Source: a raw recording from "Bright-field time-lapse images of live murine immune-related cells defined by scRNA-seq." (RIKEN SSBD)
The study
The depositors filmed single live mouse cells, then isolated each with an automated cell picker and assigned its type by single-cell RNA sequencing. One set covers three cell lines (T cell, leukemia, hematopoietic progenitor); the other covers primary blood CD4+ T, CD8+ T and B cells.

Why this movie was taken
It is one of many recordings in a collection pairing each cell's images with its sequencing-defined type; it was not chosen for any event. This cell was assigned to the leukemia line; the three lines were apparently imaged as a mixture (inferred from the file name). No treatment or stimulus is recorded; medium, temperature and substrate are unknown. Single-panel greyscale bright field, one focal plane, 20x objective, no label: brightness is optical contrast and depends on focus. 30 frames, 1 min apart, 0 to 29 min. The field is 32 x 32 µm, enlarged 4x to 0.08 µm per pixel, with fixed contrast and no averaging. The crop appears re-centred on the cell in each frame, so travel cannot be measured and surroundings may shift; any other cell is of unknown type.

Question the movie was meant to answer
What do the shape, outline and internal texture of this cell look like over 29 min, and do they change?

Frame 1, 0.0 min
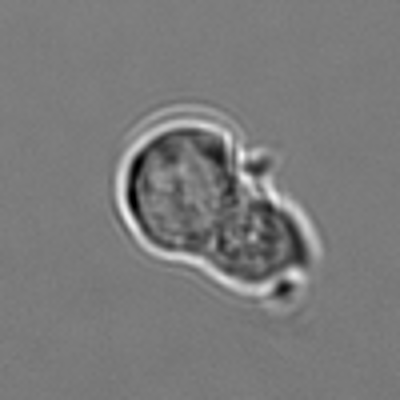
The subject is a mouse leukemia-line cell, assigned by sequencing after filming: a blood-lineage cell with a large nucleus, a thin rim of cytoplasm and an actomyosin cortex beneath its membrane. In related leukocytes, the balance of cortical tension, membrane attachment and internal pressure sets the shape. Tension rounds the cell up, while local actin growth or cortical weakening lets it polarize or bleb. With no stimulus recorded, the movie asks how far this cell's shape and interior change over 29 min.

The cell is already far from a resting sphere. It is about 19 µm long and divided by a waist into a rounded lobe roughly 9–10 µm across and a smaller, coarsely granular one. The larger lobe's broad, finely mottled interior probably holds the nucleus; the granular lobe probably holds crowded organelles and vesicles, as in the rear of a polarized leukocyte. Small knobs project at the waist and at the tip of the granular lobe, and could be blebs, short protrusions or attached debris.

A continuous outline and textured interior argue against gross lysis. Two cells pressed together, or a late division, remain possible, although the lobes' unequal size and texture make division less likely. Whether the lobes move, merge or separate should help decide.

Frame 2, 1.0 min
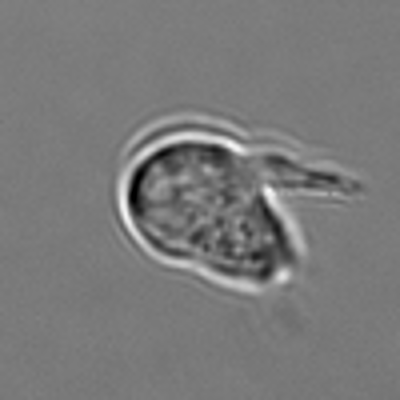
The cell is actively remodelling its cortex: within a minute it has extended a tapered, blade-like protrusion about 9 µm long from where the small knob sat at the waist. That makes the knob more likely the start of a protrusion than debris. Actin polymerization probably drives it, since the shape is flat and pointed rather than a round, pressure-inflated bleb. Several micrometres per minute is plausible for leukocyte actin protrusions, but part of the blade could have been out of focus before and swung into view.

Meanwhile the body has become more compact, about 15 µm along its former long axis, and its waist is shallower. Granules now run continuously between the former lobes, which favours one deformable cell over a touching pair or late division. The granular end has narrowed to an angular corner and its terminal knob has faded, through either retraction or a shift out of focus. Which end leads is still unclear.

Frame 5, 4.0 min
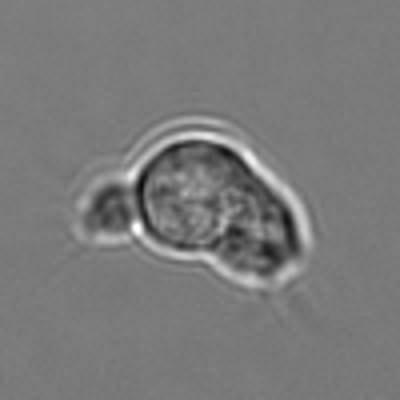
The cell withdraws one protrusion and starts another at the opposite pole, so its polarity has not settled. By 2 min the blade has become a short, broad, ruffled lobe folded against the granular end. This fits a flexible actin-rich sheet, first seen edge-on, better than a stiff spike. It probably loses its actin support and is drawn back by membrane and cortical tension: by 3 min the lobe is barely distinct from the body, and by 4 min that flank is smooth.

Meanwhile a faint nub at the far side of the large lobe at 3 min grows within a minute into a rounded knob 4–5 µm across. Its narrow base and round shape suggest a bleb, though a blurred pseudopod at another height is possible. The large lobe now shows a clearer rounded, mottled interior, strengthening the nuclear reading, while granules stay opposite the knob. Faint streaks beyond the granular tip could be retraction fibres, hinting that this end is the rear.

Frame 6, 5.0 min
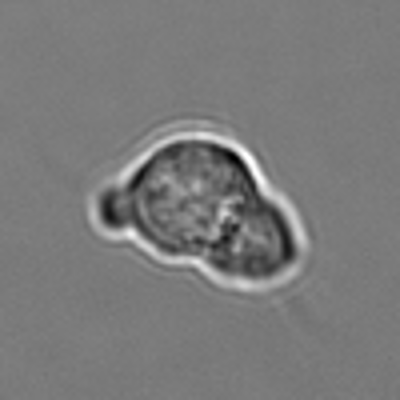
The cell begins pulling in its new knob while the opposite end rounds up and a waist re-forms, so contraction and expansion are shifting between its poles. The knob shrinks from 4–5 to about 3 µm across, and the adjacent flank of the large lobe slopes into it. This fits a bleb that has rebuilt its actin cortex and is being drawn back by myosin, though its sharper edge means some of the change may be focus.

At the other end, the angular corner becomes a smooth, rounded lobe, and the flank that was nearly straight at 4 min is now notched, so the waist is indented on both sides. Local cortical tension there could squeeze cytoplasm into the lobe. The coarsest granules now cluster at the waist, against the probable nucleus, leaving finer texture beyond. That weakens the earlier reading of this end as a granule-packed rear, although the faint streaks beyond it persist.

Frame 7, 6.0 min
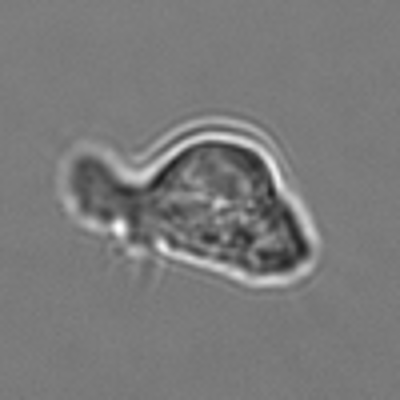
The cell reverses course and pushes out the pole it had seemed to be withdrawing. The 3 µm knob is replaced within a minute by a lobe about 6 µm across, joined to the body by a broad neck, and the whole cell lengthens from roughly 17 to 20 µm. This corrects my 5 min reading of a bleb being steadily drawn back. The wide neck and uneven underside fit an actin-supported pseudopod better, although cytoplasm squeezed in by body contraction could also enlarge it.

The body flattens along the neck's lower flank, erasing the notch there and leaving a domed opposite side. The far lobe becomes angular again, and granules spread along the flattened flank. The probable nucleus loses its clear round border, perhaps through deformation or rotation, or a focus change.

Fine streaks now extend from beneath the neck, possibly filopodia or retraction fibres anchored to the substrate. Those beyond the granular tip have faded, weakening their use as a marker of the rear.

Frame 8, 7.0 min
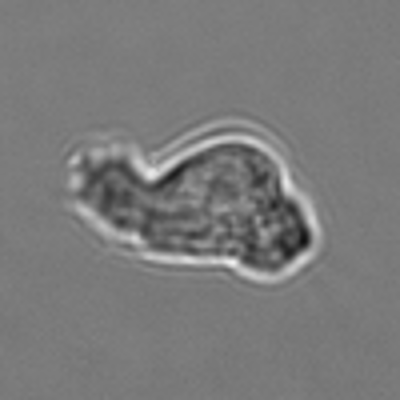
The cell consolidates its new extension and starts to travel along it, so a front-to-back axis is emerging. Total length stays near 20 µm because both ends advance together, by a little over 1 µm against the faint background texture. The neck's uneven lower side has filled out into a smooth flank continuous with the body, and fine striations run lengthwise through it. These may be cytoplasm and organelles drawn into line as material enters the lobe. The lobe's tip now carries several small bright knobs, probably ruffles or tiny protrusions from an actin-rich edge, although small blebs remain possible. Together, these changes strengthen the pseudopod reading.

At the opposite end, notches on both flanks again set off a compact lobe, and the coarsest granules lie in and just ahead of it. This revives the reading of a granule-rich, uropod-like rear, now supported by its trailing position, with the waist perhaps tightened by myosin. The probable nucleus remains under the dome, its border indistinct. The streaks beneath the neck have vanished, so any filopodia or retraction fibres there were either short-lived or have left focus.

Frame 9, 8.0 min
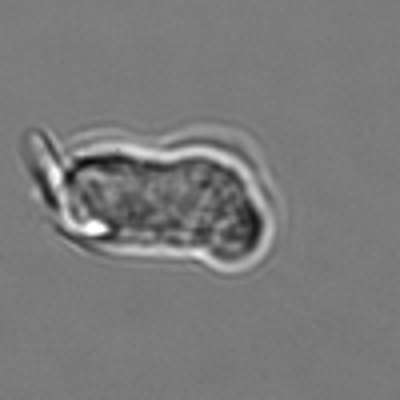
The cell moves its bulk into the extension it made over the last two minutes and raises a new thin sheet at that end. The deep notch behind the lobe is now a shallow dip, the dome has flattened, and the main body is a nearly even cylinder about 16 µm long. Cytoplasm, and perhaps the deformable nucleus, has probably flowed forward, helped by myosin contraction behind, though rolling of the cell could also lower the dome.

The small knobs at the tip have given way to a narrow blade about 7 µm long, which curves around the end into a very bright fold. It resembles the 1 min blade and is probably an actin-rich ruffle seen edge-on, which strengthens the reading of this pole as the front. The opposite pole keeps a rounded, granular lobe, notched now on only one flank, consistent with a uropod. Both ends also move more than 2 µm toward the blade in this minute, judged against the faint background texture, so the cell is travelling with this pole leading. The nuclear border is not resolved.

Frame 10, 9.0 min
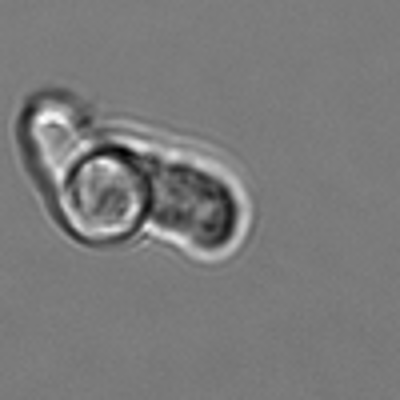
The cell keeps travelling but breaks up the even cylinder it formed at 8 min into three parts, probably by bending or lifting its front half to another height. The rear draws forward nearly 3 µm against the background in this minute, so contraction behind may have helped push up the front half. A round, sharply bordered body about 7 µm across now sits between the front protrusion and a stubby granular rear. Its contrast is reversed relative to the rear, so much of its abruptness may come from a different focal height. Its mottled interior argues against an empty vacuole. It could be the nucleus-containing part of the cell, rounded by cortical tension, or a large bleb; a second cell pressed against this one is again possible.

The 8 min blade has become a rounded lobe about 4–5 µm wide, either filled with cytoplasm or turned to show its broad face. This supports continued activity at this pole, but it is no longer clearly a thin ruffle. The rear stays compact, dark and granular, consistent with a uropod. Whether the round body merges back should show which reading holds.

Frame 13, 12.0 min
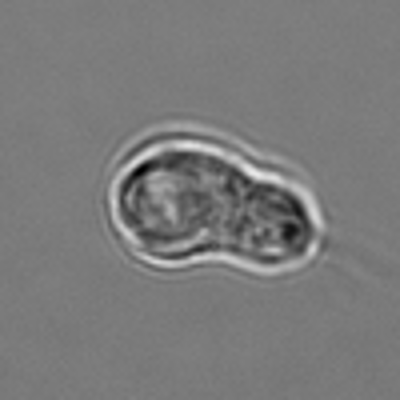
The cell takes back its front protrusion and returns to a two-lobed body, but it keeps the ground its body gained, so this front was short-lived yet productive. The protrusion first thins into a ragged, translucent sheet that reaches about 2 µm farther at 10 min, then withdraws about 2 µm in each of the next two minutes, leaving a fringe at 11 min and a smooth pole at 12 min. That pole now lies about 9 µm ahead of where this side of the body was at 3 min, against the background. The ragged phase fits an actin-rich sheet losing support rather than a smoothly shrinking bleb, although part may have left focus; in neutrophil-like cells, free-standing sheets last about a minute and most collapse into filopodium-like strands (PMC5614560).

The round body merges back: its contrast matches the rear by 10 min, its sharp inner border fades by 11 min, and it is now the 10 µm mottled lobe. That favours one cell whose nucleus-containing part sat at another height, and makes the second cell or large bleb suggested at 9 min unlikely.

The rear stops advancing. Fine streaks reappear beyond it at 10 min and sharpen by 12 min, running at least 5 µm to the limit of the view. They are probably retraction fibres and again support this pole as the rear, possibly still tethered to the substrate.

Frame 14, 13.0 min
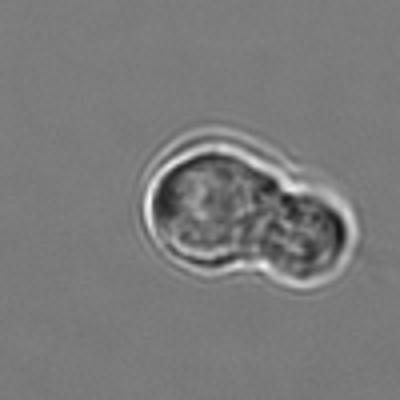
The cell sharpens its waist and rounds up its granular rear while holding its place, probably by tightening an actomyosin band between the two lobes. Overall length stays near 17 µm and the waist narrows only slightly, but the shallow dips on both flanks become abrupt notches, so cortical shape changes more than cell size. Squeezed cytoplasm and cortical tension could round the rear lobe to about 7–8 µm. Coarse granules now fill that lobe and crowd the notch, while the larger lobe remains finely mottled, keeping the nuclear reading and uropod-like rear plausible.

The rear also loses the slight corner from which the streaks extended, but a streak still leaves it. Only 2–3 µm beyond the rear is in view, so its apparent shortening says nothing about release, and the rear may round up while still tethered. A line inside the larger lobe's lower flank now follows the outline more continuously; it may be the nuclear border or a folded membrane edge. No new front has formed, and the cell barely moves against the background.

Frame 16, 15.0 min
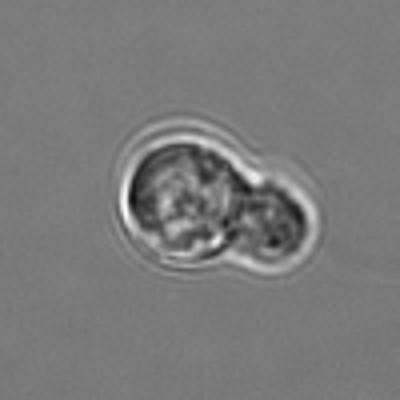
The cell keeps its two-lobed form but tightens further, shortening from about 17 to 16 µm as the larger lobe rounds to roughly 9–10 µm across. The rear moves forward about 1 µm while the far margin of the large lobe stays put, so the shortening is a drawing-in of the rear. Cortical tension probably drives this while the waist stays constricted; tilting could contribute. The lower notch is sharpest at 14 min and opens into a broader angle by 15 min, so the constriction is not progressing as a dividing furrow would.

The line along the larger lobe's lower flank breaks up at 14 min, and by 15 min that flank carries a thin, ragged ledge and a bright fold beside the waist. This favours the folded-membrane reading over a nuclear border, and may be a small actin ruffle starting there. The lobe's interior also becomes coarser, with dark granules near its upper flank, through organelle movement or a focus shift. A curved border facing the waist may now mark the nucleus.

Faint streaks still trail beyond the granular rear, so it probably remains tethered as it moves.

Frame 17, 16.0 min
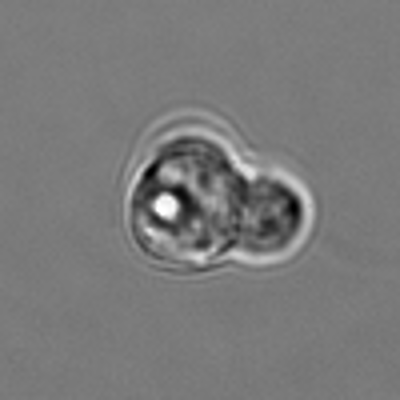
The cell appears to restart protrusive activity in its larger lobe, probably partly along the viewing axis. A roughly 2 µm, intensely bright spot with a dark surround appears within a minute, on the side away from the granular rear. A short protrusion or small bleb seen end-on could focus light this way. A newly closed macropinosome, another vacuole or a refractile droplet is also possible, and a focus shift could have exaggerated its appearance.

The ragged ledge from 15 min is replaced by a smoother, thin-edged margin that wraps from the lower flank toward the far pole. This favours an actin sheet spreading or folding over the body. A dark shoulder separates that region from a dome on the opposite flank, suggesting uneven cortical tension.

The cell shortens further to about 15 µm, and its rear lobe becomes rounder and slightly smaller, with less distinct granules. Cytoplasm may be moving into the large lobe, although tilting could produce the same change. The waist holds and faint streaks persist beyond the rear.

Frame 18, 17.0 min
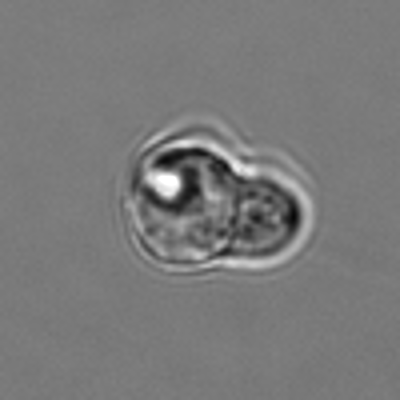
The cell keeps remodelling the surface of its larger lobe, while the constriction behind it relaxes. The intense round spot becomes a wedge about 3 µm long, shifts nearly 2 µm toward the domed flank and tapers to the far margin. This connection to the edge favours a small protrusion or ruffle tilting from end-on to side view, or a fold closing over fluid. It weakens the closed vacuole or droplet readings from 16 min, although an organelle pressed against the membrane is still possible.

The dome beside it flattens and its dark shoulder spreads into a broad band, while a thin margin now outlines much of the far pole, consistent with an actin sheet wrapping around the body.

The notches on both flanks become shallower and the rear lobe broadens into the body, with distinct granules again. Probably actomyosin tension at the waist has eased and cytoplasm has moved back, which weakens the 16 min suggestion of lasting transfer forward. The granules' return may partly reflect focus.

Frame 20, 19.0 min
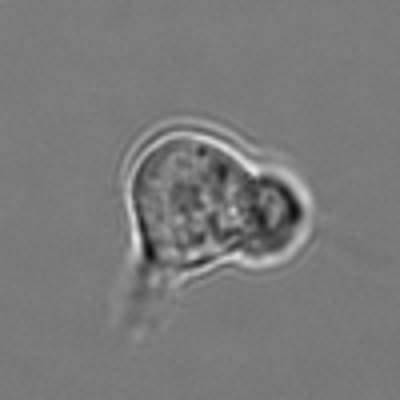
The cell gives up the surface structure on its domed flank and pushes a new thin sheet from the opposite flank of the large lobe. By 18 min the bright wedge has shrunk to a dimmer spot near the domed margin, and by 19 min it is gone, leaving that flank smooth. A small protrusion or fold being resorbed fits best, although a shrinking vacuole or rolling of the cell remains possible.

Within the last minute, a translucent, ragged sheet about 6 µm long appears at a newly drawn-out corner of the large lobe. Actin polymerization probably drives it, since it is thin and streaked rather than a rounded bleb; its blur suggests that it lies at another height.

The waist sharpens again and the rear lobe shortens while the large lobe stays broad and granular, so myosin contraction may be pushing cytoplasm forward. The eased waist at 17 min was therefore transient. Faint streaks persist beyond the rear, supporting the same front-to-back axis with a shifted front.

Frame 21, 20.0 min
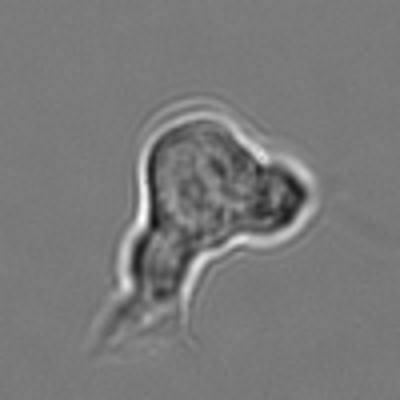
The cell turns its thin sheet into a thick, cytoplasm-filled pseudopod, strengthening the reading of a new front. Within a minute, a column about 4 µm wide and 6 µm long has filled out between the large lobe and the sheet, with lengthwise striations and a dark granule near its end. Beyond it, a translucent fan reaches about 5 µm farther, with straight ribs and a trailing filament at its edge. Actin polymerization probably leads, with cytoplasm following under contraction of the body. The protrusion's tip advances about 3 µm against the background while the dome opposite stays put, so this is real extension rather than a body pulling away from an anchored sheet. The sharper margins suggest that the fan has also moved closer to focus.

The large lobe narrows and the rear lobe shrinks to an angular tip, consistent with both giving up volume, although tilting could contribute. The mottled probable nucleus stays in the large lobe. Faint streaks still trail from the rear, so the front-to-rear axis is now strongly bent.

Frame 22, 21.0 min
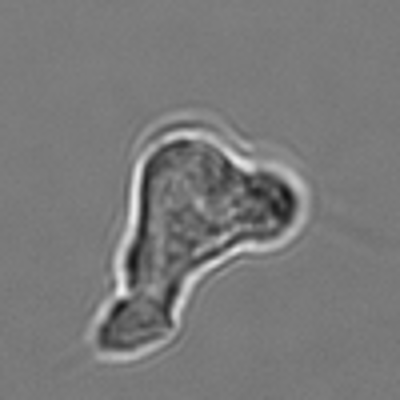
The cell compacts its front and begins drawing its body toward it: the translucent fan becomes a foot about 6 µm wide and 4 µm long, with a sharp outline and darker interior. Cytoplasm has probably entered the actin-rich sheet, or the sheet has thickened by folding back. A move into focus could sharpen the edge, but would not by itself explain the lost ribs and trailing filament.

The front gains almost no reach. Its tip stays within about half a micrometre of where it was at 20 min against the background, while the dome opposite advances about 1 µm toward it, and the large lobe narrows and now tapers smoothly into the column. This fits contraction drawing the body toward a foot that holds its place, perhaps by adhesion, better than retraction of the foot as a whole. A shallow neck sets the foot apart, and granular texture extends almost to it.

The probable nucleus is harder to delimit, perhaps because it is deforming or out of focus. The rear lobe becomes blunter but remains dark and granular, with streaks trailing beyond it, so the bent axis persists.

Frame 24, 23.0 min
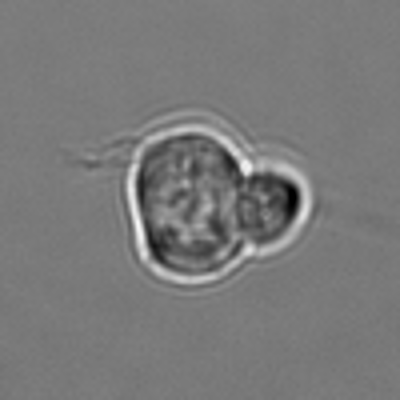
The cell withdraws the front it built from 19 to 21 min and contracts back to two lobes. By 22 min the foot has become a ragged stub about 3 µm across and most of its column has merged into the large lobe; by 23 min that pole is smooth. The span from dome to former foot falls from about 19 to 16 and then 13 µm. Most of this is true withdrawal: the tip retreats about 5 µm against the background while the dome advances only about 1 µm. Loss of actin support with myosin-driven retraction fits best. The gain is not wholly lost, because the body's margin on that side still lies about 4 µm beyond its 18 min position.

The rear lobe rounds up behind abrupt notches on both flanks as the waist re-forms, and streaks still trail beyond it. The large lobe becomes broader and coarser inside, as returning cytoplasm or a focus shift could produce.

Within the last minute, wavy filaments about 5–6 µm long appear opposite the rear. They could be filopodia or the edge of a blurred sheet starting another front, although retraction fibres are possible.

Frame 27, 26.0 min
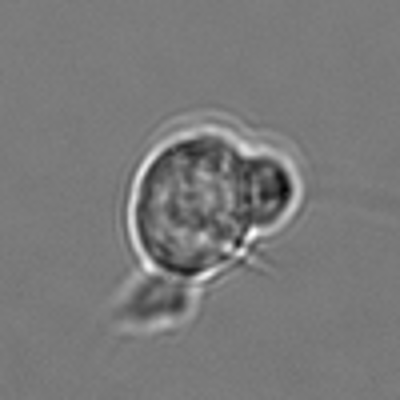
The cell abandons the front its filaments seemed to be starting and sends a new one from another part of the large lobe. By 24 min the filaments branched from a dark, tapered base and reached about 7–8 µm, fitting a small actin-rich protrusion with filopodia. By 25 min they had vanished, leaving a gap in the outline at that corner, and by 26 min it is smooth. Rupture is unlikely because the body keeps its texture and contrast; a thin sheet out of focus over the edge could explain the gap.

Within the last minute, a blurred protrusion about 6 µm wide and 4–5 µm long appears on the flank near the 19–21 min front. Its dark interior and uneven edge favour a pseudopod at another height, though a bleb is possible. A fold and fine spikes also appear at the nearby notch, perhaps ruffling and filopodia.

The rear lobe projects less and the opposite notch becomes shallower, so cytoplasm may have moved forward. The rear itself advances about 2.5 µm against the background over these three minutes, and the whole body shifts a similar distance toward the new protrusion. Streaks persist beyond the rear, which keeps its side of the cell while fronts come and go.

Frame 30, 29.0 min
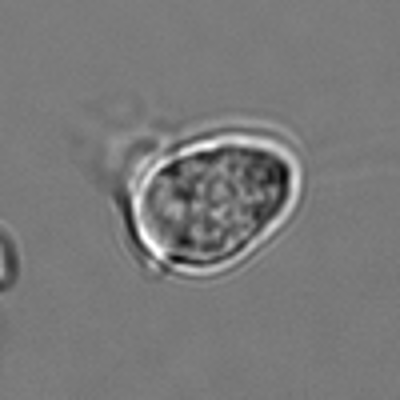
The cell advances toward its last protrusion as that protrusion disappears, relaxes its waist and starts a new sheet on the side away from its rear. The blurred protrusion shrinks to about 5 by 3 µm by 27 min and is gone by 28 min. Its tip pulls back about 1.5 µm in the first minute, and the body moves roughly 4 µm by 29 min, bringing its edge close to where the tip had reached. Withdrawal and absorption into the advancing body probably both contribute, leaving pseudopod versus bleb unresolved. The spikes at the notch vanish within the first minute.

The notches shallow progressively until the rear lobe merges into a smooth, egg-shaped body about 14 µm long. Easing actomyosin tension at the waist probably lets cytoplasm redistribute, and granules now spread through the cell, although tilt and focus could contribute.

A faint fringe at 28 min becomes a translucent, uneven sheet reaching roughly 6 µm by 29 min, with a dark fold along the adjoining flank. This fits an actin-rich lamella at another height. The body moves about 2.5 µm in that minute, but nearly at right angles to the sheet, so the sheet is not yet steering it. Streaks persist beyond the former rear lobe and swing to a new angle as the rear moves, as if held at their far ends. Across the movie, short-lived fronts repeatedly reshape and carry forward an apparently intact cell; whether this last one would endure is unknown.

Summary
In other work, migrating leukocytes extend an actin-rich front and retract a uropod at the rear (PMC2808253). This leukemia-line cell appeared to crawl in that way without settling on one front. Against the faint background texture it moved about 18 µm overall in 29 min, with its granular lobe on the trailing side. A blade seen at 1 min was gone by 4 min without moving it. A broad pseudopod from 6 min carried the body about 9 µm at roughly 2 µm per minute, then was withdrawn by 12 min. The rear next drew in slowly. A sheet at 19 min filled with cytoplasm by 20 min, compacted at 21 min and was withdrawn by 23 min, leaving the body's edge about 4 µm farther that way. A filament-bearing protrusion brought little, but the body moved into the place of a blurred one seen at 26–27 min. A new sheet appeared at 28–29 min.

A waist between the larger lobe, which probably holds the nucleus, and the granular rear lobe tightened and relaxed repeatedly before vanishing by 29 min. Changing myosin tension probably contributed. The rear kept its side of the cell and trailed faint streaks from 1 to 5 min and again from 10 min. The body never visibly lysed or divided.

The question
The movie answers the outline part clearly: the cell is polarized, and its shape changes within single minutes. It is two-lobed at 0 and 13 min, elongated with a pseudopod at 7 min, sharply bent with a ribbed sheet at 20 min and egg-shaped with a new sheet at 29 min.

It answers the texture part only partly. Granules concentrate in or near the rear for much of the movie and are spread widely at 29 min, but one focal plane cannot separate organelle movement from tilt or focus. The nucleus is never securely outlined. One cell cannot show what is typical, although two of three other recordings of this line also keep a narrow rear while their fronts change. Travel can be read only relative to the background, not on an absolute map of the dish.

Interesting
1. The rear outlasts every front, and most broad fronts leave the body farther forward when they go. Lack of a guiding cue need not explain their short lives: in neutrophil-like cells, pseudopod sheets last about a minute even in uniform attractant (PMC5614560). A stable uropod-like pole may instead keep the cell on course while fronts turn over. I am confident of the pattern, less of the cause. Test with actin and myosin reporters, with and without a chemokine gradient, in uncropped recordings.

2. The waist tightens and relaxes without dividing the cell (sharp at 13 min, shallower at 17, sharp at 19, gone by 29). It could be a contractile band that moves cytoplasm between lobes, or simply the cell bending around a stiff nucleus. I am confident in the outline changes, unsure of the mechanism. Test with labelled myosin and nucleus, 3D imaging and myosin inhibition.

3. The streaks behind the rear stay on nearly the same line of the background from about 14 to 28 min while the rear travels about 7 µm, as retraction fibres anchored to the dish would. They are faint or absent at 6–9 min, when the rear moves fastest, so letting go of tethers may free the cell to advance. I am fairly confident that they are tethers, unsure that they restrain the cell. Test with a membrane label, near-surface imaging of adhesions and non-adhesive substrates.

